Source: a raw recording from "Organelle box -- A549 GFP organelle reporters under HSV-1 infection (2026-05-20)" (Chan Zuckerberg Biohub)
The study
Live A549 human lung adenocarcinoma cells, each well carrying one GFP-tagged organelle marker, were filmed uninfected or with mCherry-tagged herpes simplex virus 1 (HSV-1) at MOI 3. The collection allows organelles to be compared with and without infection.

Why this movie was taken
It is one of 9 uninfected control fields for the RAB11A marker; 16 fields of another well (C5) were infected. Fields of one well may overlap and are not independent replicates. Top left: GFP-RAB11A (recycling endosomes), a maximum projection that may not span the full cell depth. Top right: label-free phase reconstructed from brightfield, one plane. Bottom left: the mCherry channel, which reports virus in infected wells, one plane; no virus was added here. Bottom right: Hoechst (DNA), one plane. Spinning-disk confocal, 0.349 µm per pixel. Eight frames, 3 h apart, at 0 to 21 h after virus was added to the infected wells; cells can move, divide or detach unseen between frames. Fluorescence uses fixed contrast and gamma 0.7, and the brightest parts can saturate. Bleaching, drift and focus are uncorrected. The field was not chosen for what it shows and may be uneventful.

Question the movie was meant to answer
Without virus, do the RAB11A signal, the cells and their nuclei change over 21 h, and if so how?

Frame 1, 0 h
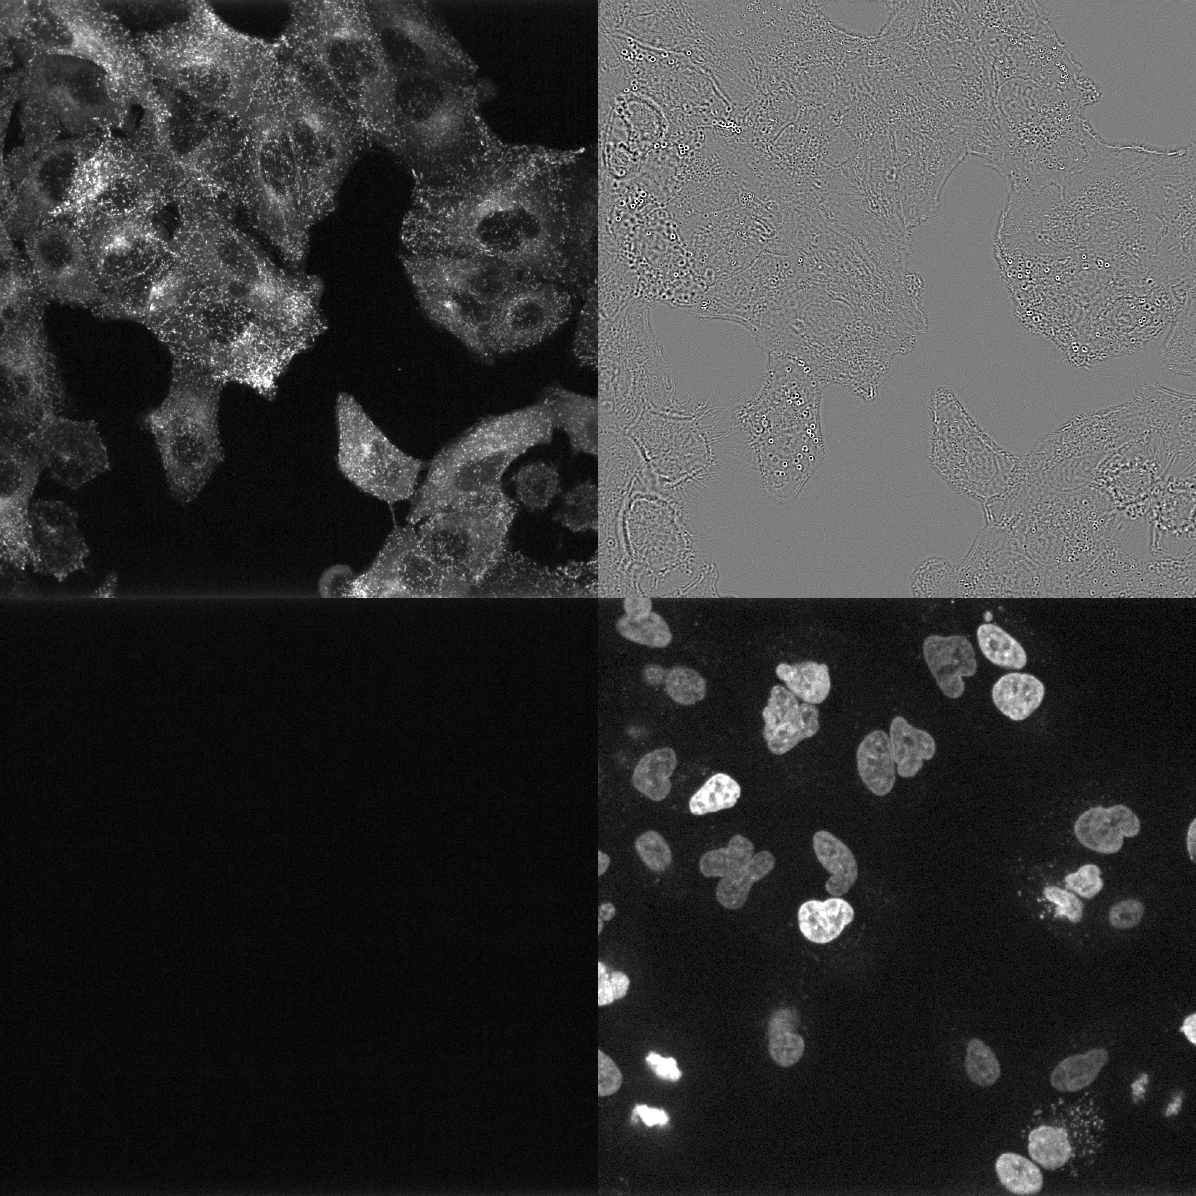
These are A549 lung adenocarcinoma cells growing as a patchy epithelial sheet, and GFP-RAB11A marks their recycling endosomes. RAB11A is a small GTPase. In its GTP-bound form it sits on membranes and recruits effectors and motors that return internalised receptors and adhesion proteins to the surface, with vesicles moving between a store near the centrosome and the cell edge. Other work shows that RAB11 vesicles also supply membrane for cytokinesis and that herpesviruses exploit endosomal membranes, so this virus-free field sets the baseline for the infected wells.

The cells now look attached and active. RAB11A lies in many small puncta over a diffuse, probably cytosolic pool; some cells gather them into dense patches, one close to a free margin, and expression differs between neighbours. The nuclei exclude most of the GFP. Many nuclei are lobed and differ in Hoechst brightness, plausibly reflecting this line's abnormal ploidy and cell-cycle differences, and a few have small satellite bodies resembling micronuclei.

The population is probably proliferating: two pairs of adjacent cells, one beside a gap and one of rounded cells, each carry compact chromatin masses, suggesting late mitosis. Hoechst-positive specks beside a few nuclei could be dye in lysosomes or DNA debris. The mCherry channel is blank, as expected.

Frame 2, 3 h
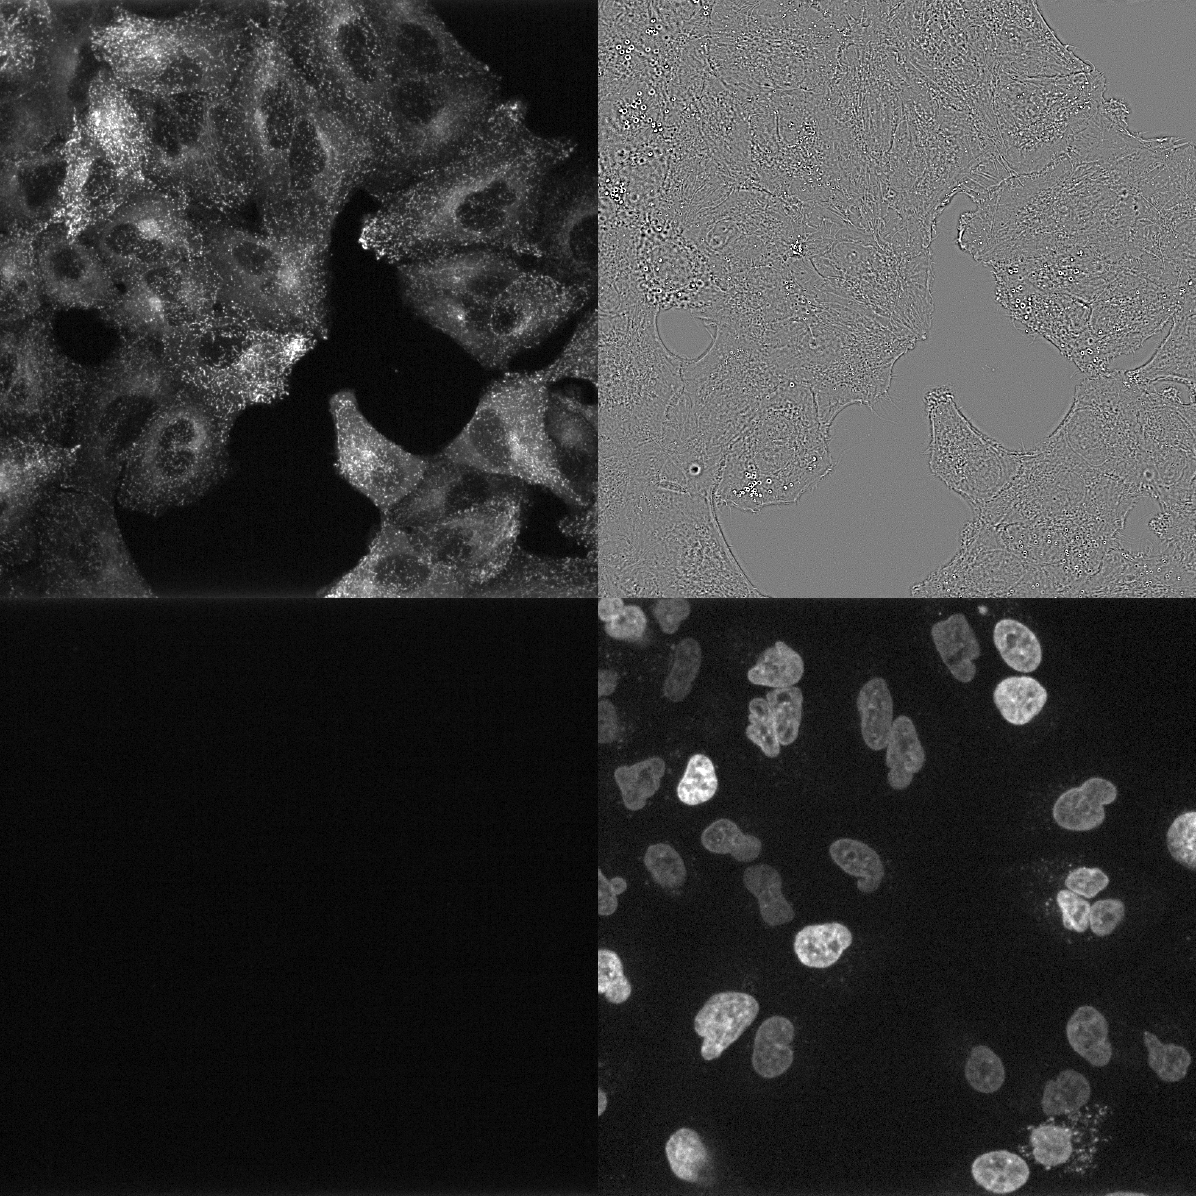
The dividing cells have completed mitosis and re-entered interphase, and the sheet is spreading into its gaps. Where the two compact chromatin pairs lay, there are now larger, textured nuclei in flattened cells, and the rounded cells are gone. This supports the late-mitosis reading: the presumed daughters decondensed their chromatin, rebuilt their envelopes and reattached, although the steps in between fell unseen. The first pair spread into the neighbouring space, helping to reduce that gap to a small rounded hole.

Elsewhere a cell has pushed a protrusion most of the way across the narrow neck of the large gap, its tip dense with RAB11A; the neck has shrunk from about 25 to 7 µm of open space. The once nearly isolated cell now has broad contact with its neighbours. Recycling endosomes probably deliver integrins and membrane to such edges, as in other migrating cells, but this movie doesn't show cargo. One margin-associated RAB11A patch persists, so that polarity lasts for hours. A cross-shaped nuclear figure has resolved into two nuclei, suggesting overlap rather than one lobed nucleus. mCherry remains blank.

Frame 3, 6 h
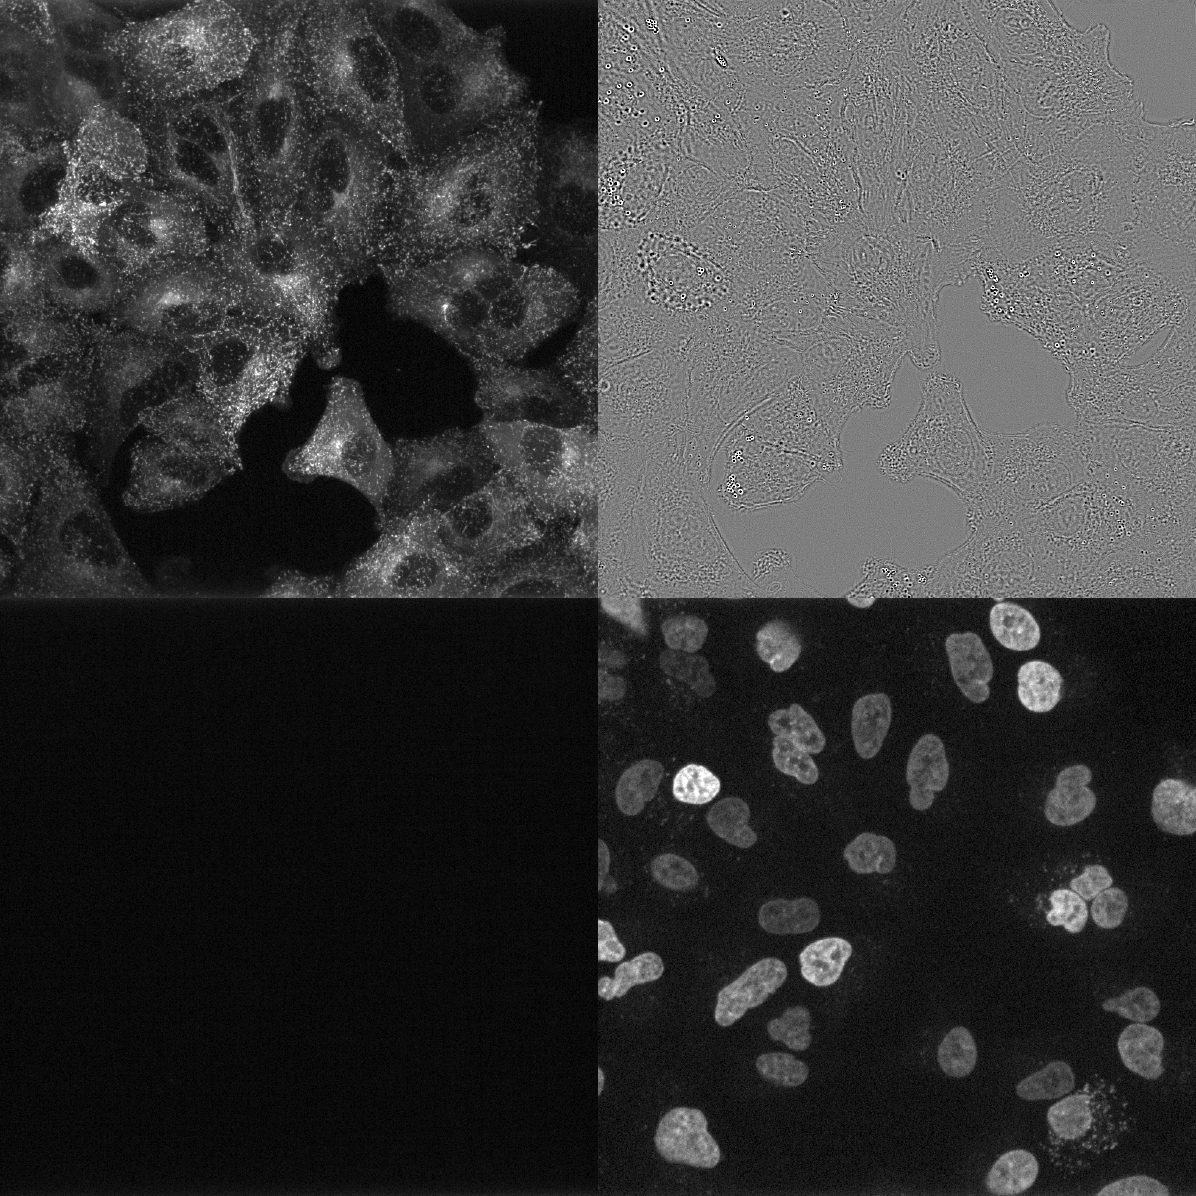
The sheet keeps closing its gaps, mainly by cells crawling and spreading. Cells have covered the small rounded hole and a lower gap, and the cell that pushed into the neck has joined the opposite sheet. Its RAB11A-dense tip is gone, with puncta now dispersed and gathered near the nucleus. Contact probably dismantled the leading edge and redirected recycling, although the 3 h interval hides the order. The opposite margin keeps its RAB11A patch beside open space. The cell facing it has broadened and shifted its body and nucleus into the gap, with RAB11A along its front.

Below the patch-bearing margin, two small, dim nuclei replace one larger nucleus, so that cell probably divided unseen. In the three-nucleus cluster, RAB11A puncta outline a separate cell around the dimmest nucleus, so the cluster is not one multinucleate cell. Beside it a bright RAB11A focus has grown a thin line about 5 µm long. In other cells RAB11 occurs on long membrane tubules and is recruited to primary cilia (PMC11980590), so either is possible. Hoechst specks persist around the cluster and another nucleus without a clear rise in number, plausibly dye held in lysosomes. mCherry stays blank.

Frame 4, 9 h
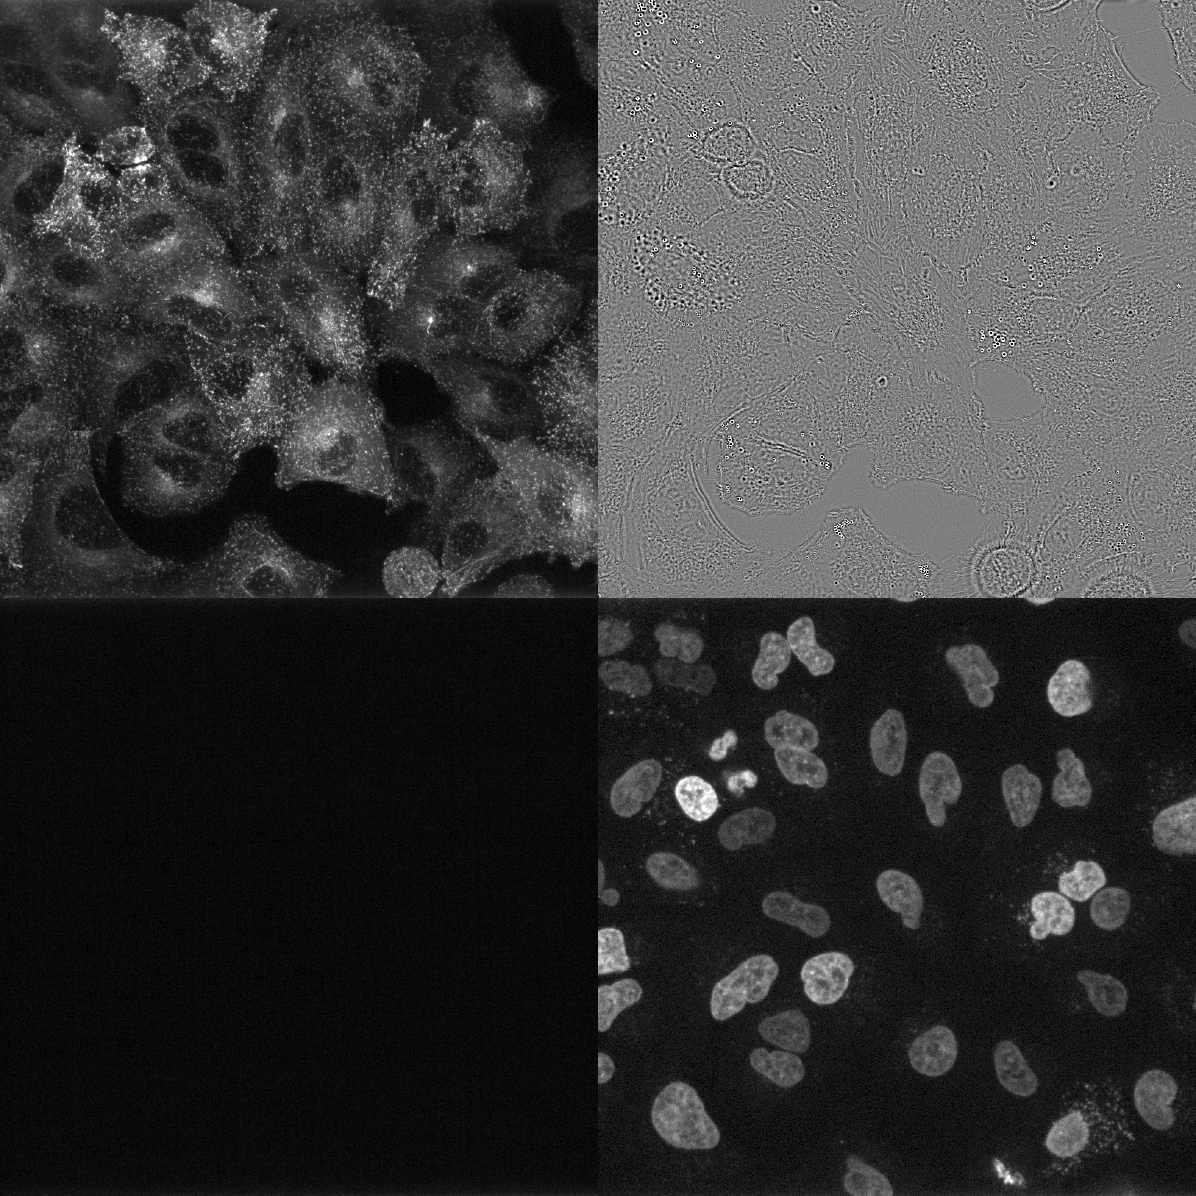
The population is dividing as well as spreading. Inside the sheet, next to a RAB11A-dense cell rather than the patch at the gap, two small rounded cells carry compact chromatin, consistent with late mitosis. RAB11A is dense along the faces the two turn toward each other, most strongly in one, as expected if recycling endosomes serve the final separation, though no midbody delivery is resolved. Near the lower margin, a rounded cell holds a condensed chromatin bar, probably a metaphase plate, with RAB11A puncta dispersed evenly through its body and no brighter rim. Along the upper margin and toward the right, two single nuclei have each become two, and RAB11A-rich cells now surround the pairs, so both probably divided unseen.

The cell that had entered the gap has met the opposite sheet, splitting the space into a small hole and a crescent into which another cell is advancing. The patch-bearing cell opposite now gathers its RAB11A near its nucleus, supporting contact-driven loss of front polarity. The bright RAB11A focus beside the nuclear cluster keeps its thin line, now curved and still about 5 µm long, so this tubule or possible cilium has been present at both time points. mCherry stays blank.

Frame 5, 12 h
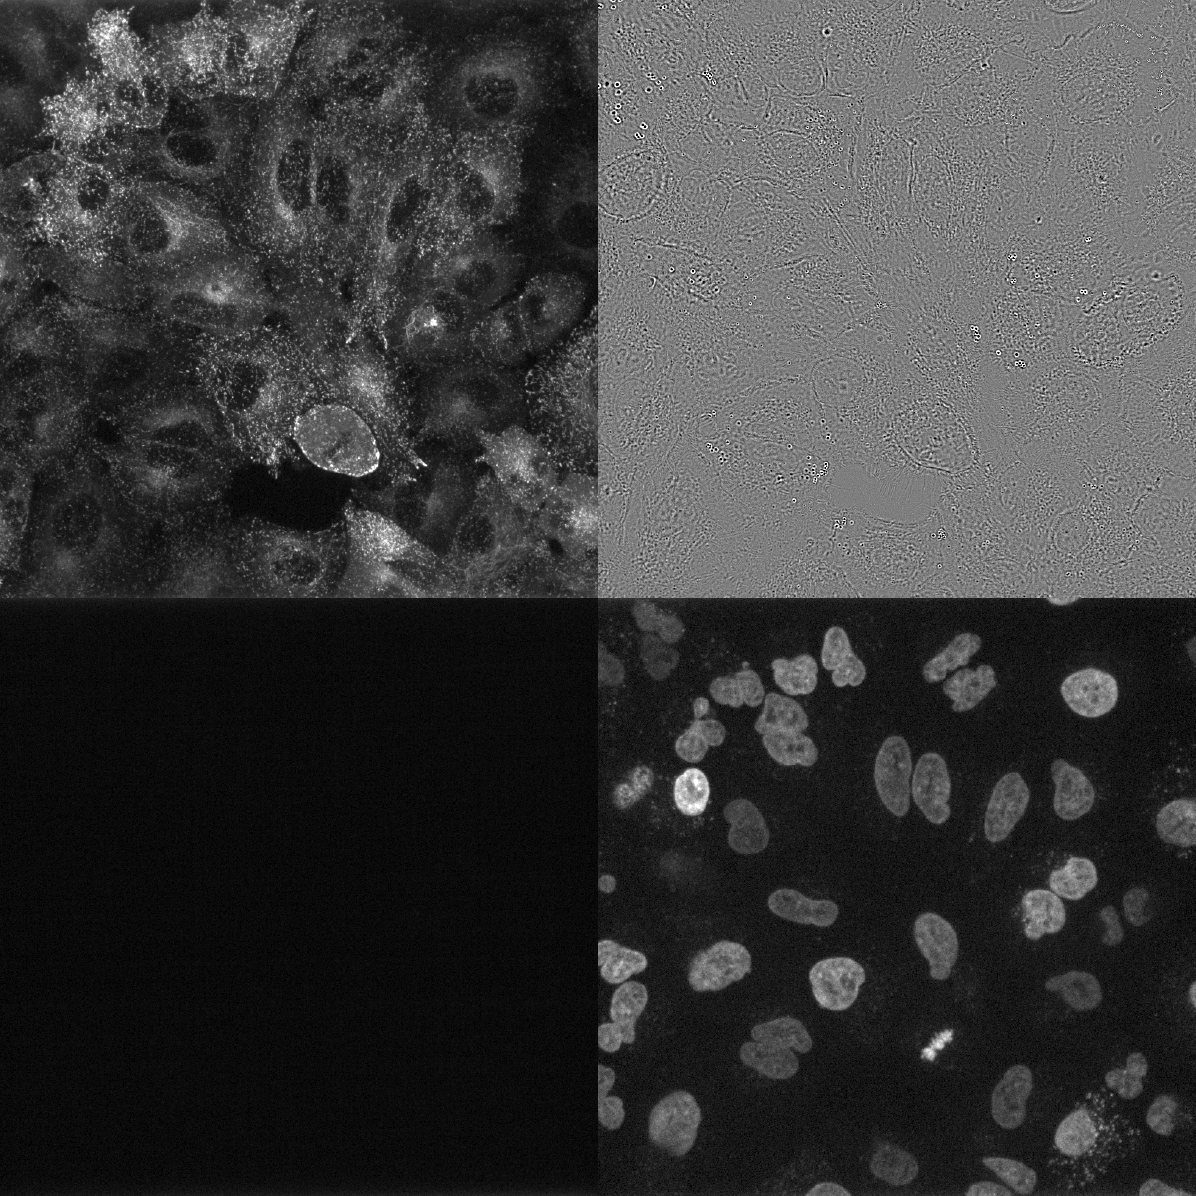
The cell that crawled into the gap and met the opposite sheet has left its spread state and entered mitosis. Its chromatin now forms a compact bar, a probable metaphase plate, and its body is a rounded oval. Its RAB11A has left the cluster beside the nucleus for scattered puncta and a rim about 1.6 times brighter than the interior, while the GFP is dim over the plate. Mitotic disassembly of the interphase microtubule array probably breaks up the recycling store. Rounding alone is a weak explanation for the rim, since the equally rounded metaphase cell at 9 h had none; cells may differ in how much RAB11A sits at the surface.

The late-mitosis pair has probably become two lobed interphase nuclei beside RAB11A-rich areas, one with a satellite body, and the earlier metaphase cell has flattened, probably into daughters at the lower margin. Single nuclei near the upper and lower right have each been replaced by two, suggesting unseen divisions. So has the separately outlined member of the three-nucleus cluster, though lobing is possible there. Near the sheet's brightest nucleus, one nucleus has become two small touching bodies and another a dim blur outside the Hoechst plane, so both may be dividing.

Neighbours have closed the small hole and the upper-right gap, so crowding has not visibly stopped proliferation. mCherry stays blank.

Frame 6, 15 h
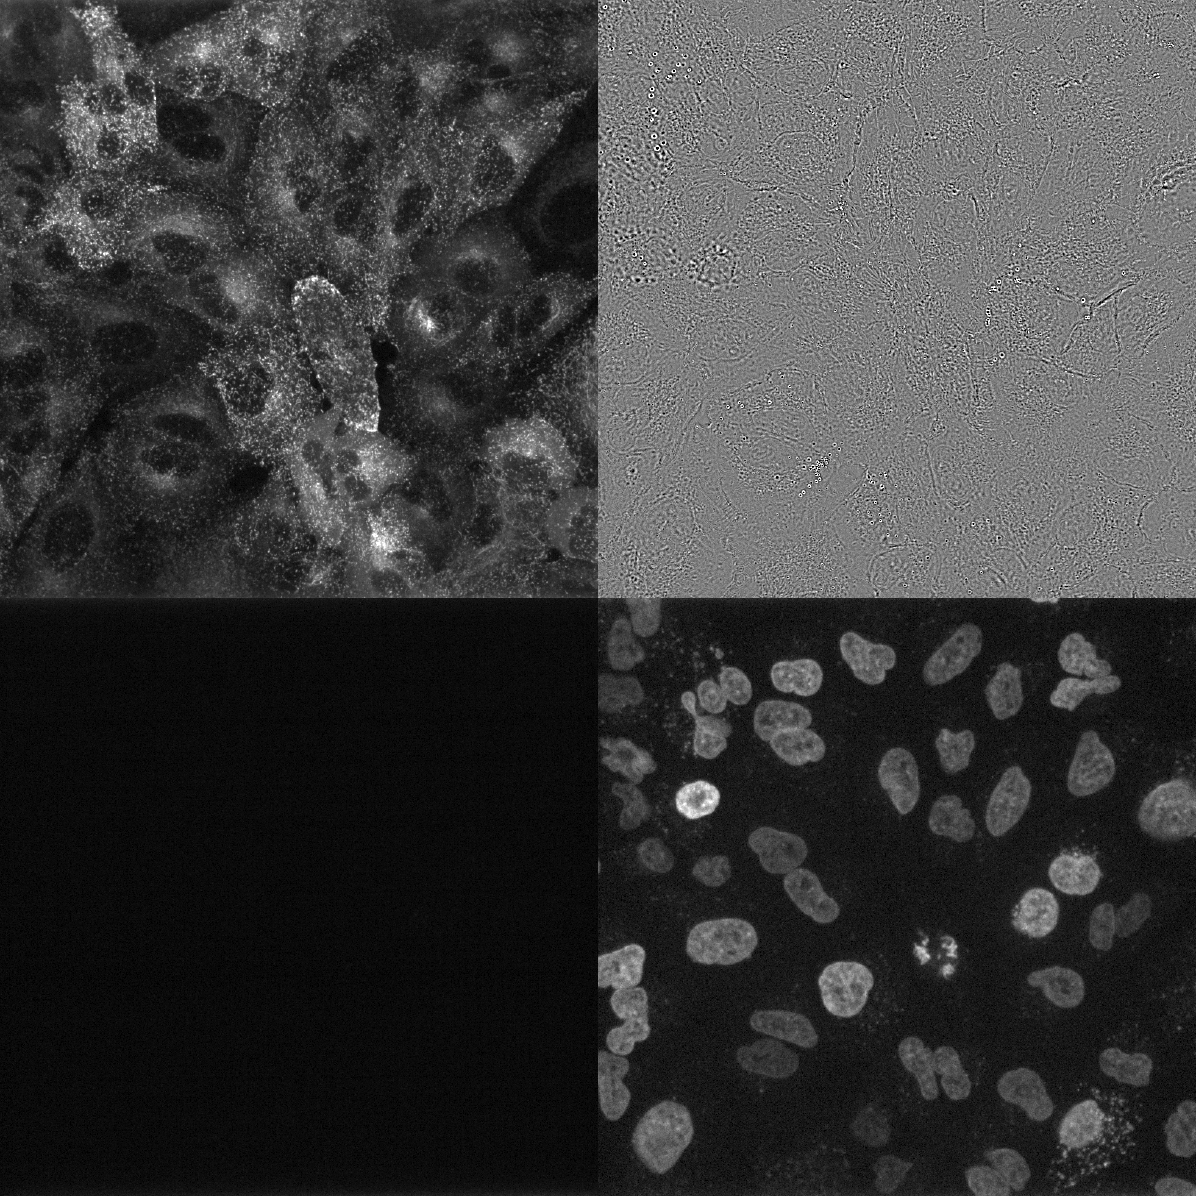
The metaphase cell at the gap has probably finished dividing, and a neighbour has entered mitosis. Two small, adjacent nuclei replace the chromatin bar, in a spread RAB11A-rich area covering much of the former gap. The daughters have therefore probably re-formed interphase endosomes and spread into open space, leaving only small holes; bare area has fallen from about 29% of the field at 0 h to under 1%.

Just above, a lobed interphase nucleus has become uneven clumps of condensed chromatin in two groups. That cell's RAB11A lies in scattered puncta and in two bright caps at the ends of its long axis, not in a continuous rim, and open slits beside it suggest it retracted from its neighbours. Anaphase fits, but the cell is elongated rather than round and the two groups separate across its short axis. A tilted prometaphase ring, faulty segregation or apoptotic fragmentation remain possible.

Two more single nuclei, in the upper centre and upper right, have each been replaced by two smaller, irregular ones, probably through unseen divisions. Near the sheet's brightest nucleus, the dim blur has given way to two small interphase nuclei and the touching bodies to two separate nuclei, which supports two further divisions. The upper-margin pair has moved apart, from about 14 µm at 9 h to 26 µm, as separating daughters would. Proliferation continues in the nearly closed sheet, and mCherry stays blank.

